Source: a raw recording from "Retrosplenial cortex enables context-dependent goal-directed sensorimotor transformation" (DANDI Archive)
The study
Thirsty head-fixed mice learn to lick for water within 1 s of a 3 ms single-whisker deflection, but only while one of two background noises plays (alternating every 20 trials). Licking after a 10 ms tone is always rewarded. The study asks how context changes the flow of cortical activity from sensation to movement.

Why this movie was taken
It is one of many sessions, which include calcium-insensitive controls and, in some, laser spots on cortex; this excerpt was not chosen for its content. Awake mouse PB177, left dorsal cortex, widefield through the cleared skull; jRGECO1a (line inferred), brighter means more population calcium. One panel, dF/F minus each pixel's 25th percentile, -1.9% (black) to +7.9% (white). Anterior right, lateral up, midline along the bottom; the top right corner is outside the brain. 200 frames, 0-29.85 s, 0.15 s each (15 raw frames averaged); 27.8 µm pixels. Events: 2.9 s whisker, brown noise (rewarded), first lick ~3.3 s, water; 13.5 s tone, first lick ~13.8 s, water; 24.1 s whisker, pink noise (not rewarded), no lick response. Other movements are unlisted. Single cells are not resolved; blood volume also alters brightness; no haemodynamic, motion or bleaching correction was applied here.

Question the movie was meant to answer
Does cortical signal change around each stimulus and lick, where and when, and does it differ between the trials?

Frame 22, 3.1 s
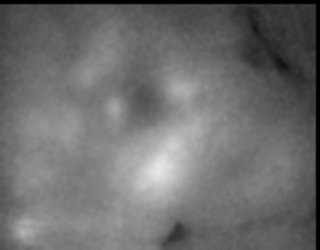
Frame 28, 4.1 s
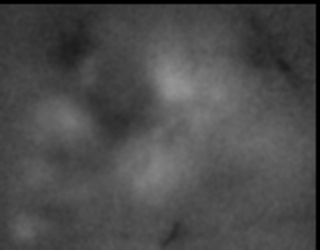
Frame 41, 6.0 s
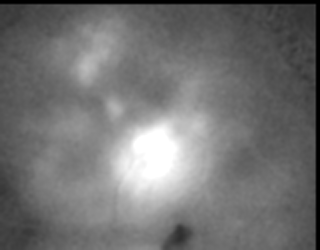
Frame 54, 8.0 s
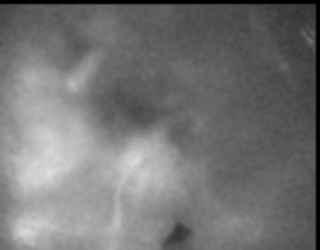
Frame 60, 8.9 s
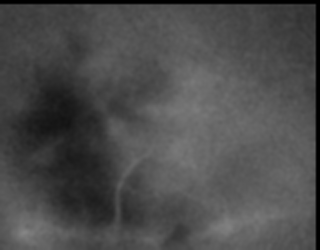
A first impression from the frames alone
Movement-like responses fall into two types. Seen: at 3.1-3.3, 11.1, about 14.1 and 19.2 s, tongue-jaw and frontal cortex are active, the anterolateral dark streak appears and the whisker column is weak or fading after touch. At 5.3-7.7 s the hindlimb-trunk flare is as large or larger, yet the tongue-jaw site, frontal arc and clear dark streak are mostly missing, while the whisker column is bright. Inference: there may be a mouth-plus-body type and a body-plus-whisker type. The streak may be an optical marker of jaw or head force, so 11.1 and 19.2 s may be unlisted licks or, if the task includes them, responses on no-stimulus trials.

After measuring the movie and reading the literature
Dark edge streak marks mouth movements in mouse
In two brain-imaging movies of one mouse, a thin dark streak at the brain's edge appears in all three recorded licking responses and at two unlisted moments, but not in strong limb-area flares, so it probably marks mouth movement rather than nerve activity.

When a mouse licks, its tongue-jaw cortex should light up; when it shifts its body, limb and trunk cortex should. The first reader proposed two movement types plus an optical jaw marker. No lick trace, jaw angle or limb video was available, so cause and behaviour are inferred; and the two-type claim, which could be tested, failed.

The contrast in this movie is real. At both recorded licks and at 11.1 and 19.1 s (4 events) the tongue-jaw spot rises 3.3-5.9% with limb cortex. From 5.3 to 7.2 s limb cortex rises about as much or more, up to the display ceiling, while the jaw spot gains at most 0.6% and whisker cortex 2.3-4.0%. Frontal cortex is not missing: anterolateral motor cortex gains up to 1.5%, equal to 19.1 s. The jaw spot also exceeds 3% raw at 6.0-6.15 s without a streak.

The strongest part is the dark streak. Across two movies of mouse PB177 it appears at 3 of 3 recorded lick responses, 0 of 3 no-lick trials and 0 of 3 limb bouts above 5% outside licking, plus 11.1 and 19.1 s, using pixels chosen from the first lick only. Its core falls below baseline beside nearly unchanged flanks and brightens in the flare, so it is not shading. In a tdTomato mouse, where calcium cannot contribute, a broad anterolateral darkening occurs at 2 of 2 licks and at no other time. I infer an optical sign of mouth movement, about 75%; jaw muscle is one possible cause. A whole-head shift could not be measured without the raw baseline. Averaging and percentile subtraction could not create the event pattern, though division by a dim edge baseline could enlarge it.

The 11.1 and 19.1 s events are then probably unlisted mouth movements. Hidden no-stimulus trials would break the 6-10 s spacing in Methods.

Across the five jRGECO1a movies, jaw/limb ratios are graded, 0.29-0.80, with values near zero mainly in PB177; whisker brightness does not reliably accompany limb events. Graded mixing is simpler, and overlapping yet separable mouth and limb maps are known (PMC7332290).

The source paper tracks jaw and whiskers and includes tdTomato controls; in the passages read I found no streak and no sorting of spontaneous movements, and its figures could not be viewed. Jaw-muscle optical artefacts are known in human near-infrared imaging (PMC6953699). What is left as new is a localised edge streak in one mouse: useful as a warning and a possible lick flag. The session's piezo and jaw-angle record would decide it.

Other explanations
1. Continuum: limb/trunk activation with a graded mouth component (about 75%; compatible with the main reading). For: jaw/limb increment ratios in five jRGECO1a movies run without a clear gap from 0.29 to 0.80; in PB187 jaw falls +6.8 to +3.7 while limb goes +6.9 to +8.4 after a lick. Against: in PB177 limb events sit near 0 (-0.12, 0.10, -0.02) and mouth events at 0.51-0.80. Some ratios are unreliable (limb clipping; pre-event troughs).
2. Shading beside bright cortex (about 10%). Against: core goes below baseline; flanks explain 3%; no streak at 6-7 s when global signal is as high.
3. Blood volume alone (about 10%). For: no correction; vessels brighten late; the tdTomato shadow lasts about 2 s. Against: streak is full size within one bin and ends in about 0.45 s at 11.1 and 19.1 s.
4. Whole-head shift or general body force rather than jaw (about 20%). For: motion uncorrected; no raw baseline image, so an image shift could not be measured. Against: no streak in 3 of 3 strong limb bouts; at 6 s the corner shows ripples instead.
5. Hidden no-stimulus trials at 11.1/19.1 s (under 5%).
6. Whisker brightness marks a body type (about 10%). For: +2.3 to +4.0 at 5.3-7.2 s. Against: +1.3 in the same mouse at 9.15 s, 0.0 in PB186 at 20.7 s. The flare may include whisking; weak whisker S1 at mouth events partly reflects the fading touch response.

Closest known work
Nearest: PMC7332290 (opened in passages): correlates widefield GCaMP pixels with video of tongue, whiskers and hindlimbs; licking involves limb, facial and frontal areas. Same: mouth and limb movements have overlapping, separable cortical maps, so that part here is not new. Differs: has video; no optical edge marker in the passages read.
PMC6953699 (opened in passages): human near-infrared imaging; jaw movement through temporalis muscle makes optical artefacts, abrupt ones mostly anterior. Same idea as the streak; differs in species and method.
PMC8285666 (opened in passages): similar whisker-lick task; jaw movement spreads activity, quiet trials are focal; tdTomato gives smaller midline/frontal signals. No edge streak in passages read.
PMC10255067 (opened in passages): anterolateral motor neurons in spontaneous licks and forelimb pulls, many responding to both. Fits overlap; electrophysiology.
PMC7179949 (opened in passages): decodes lick direction and paw position from widefield regions. No event typing.
Left as new: only a localised, event-by-event edge streak in mouse widefield movies that follows mouth events and not limb events, in one mouse.

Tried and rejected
Two discrete types: ratios, increments and map correlations separate PB177 only. Cross-mouse edge templates also fire at PB186 15.9 and 25.05 s, with no lick listed, and include frontal brightening. The tdTomato edge template fired at 10.2, 11.4-12.3 s and other unlisted times, which looked unspecific; the plain darkening measure was lick-only, so I give both. Without re-alignment the sister-movie core passes 0.4 only at 3.15-3.6 s, and even aligned it covers 13 of 17 jaw>3% frames. Raw core darkening alone is not specific. Shading tested and rejected.
Processing: 15-frame averaging, 0.8 px smoothing and subtraction of a fixed 25th percentile cannot make a streak that comes and goes at these events; averaging limits timing to 0.15 s and hides lick-rate pulsation. The dF/F division by a session-wide 5th percentile could enlarge small light changes at a dim edge. Display clipping caps limb values. The 30 s excerpt limits the counts.

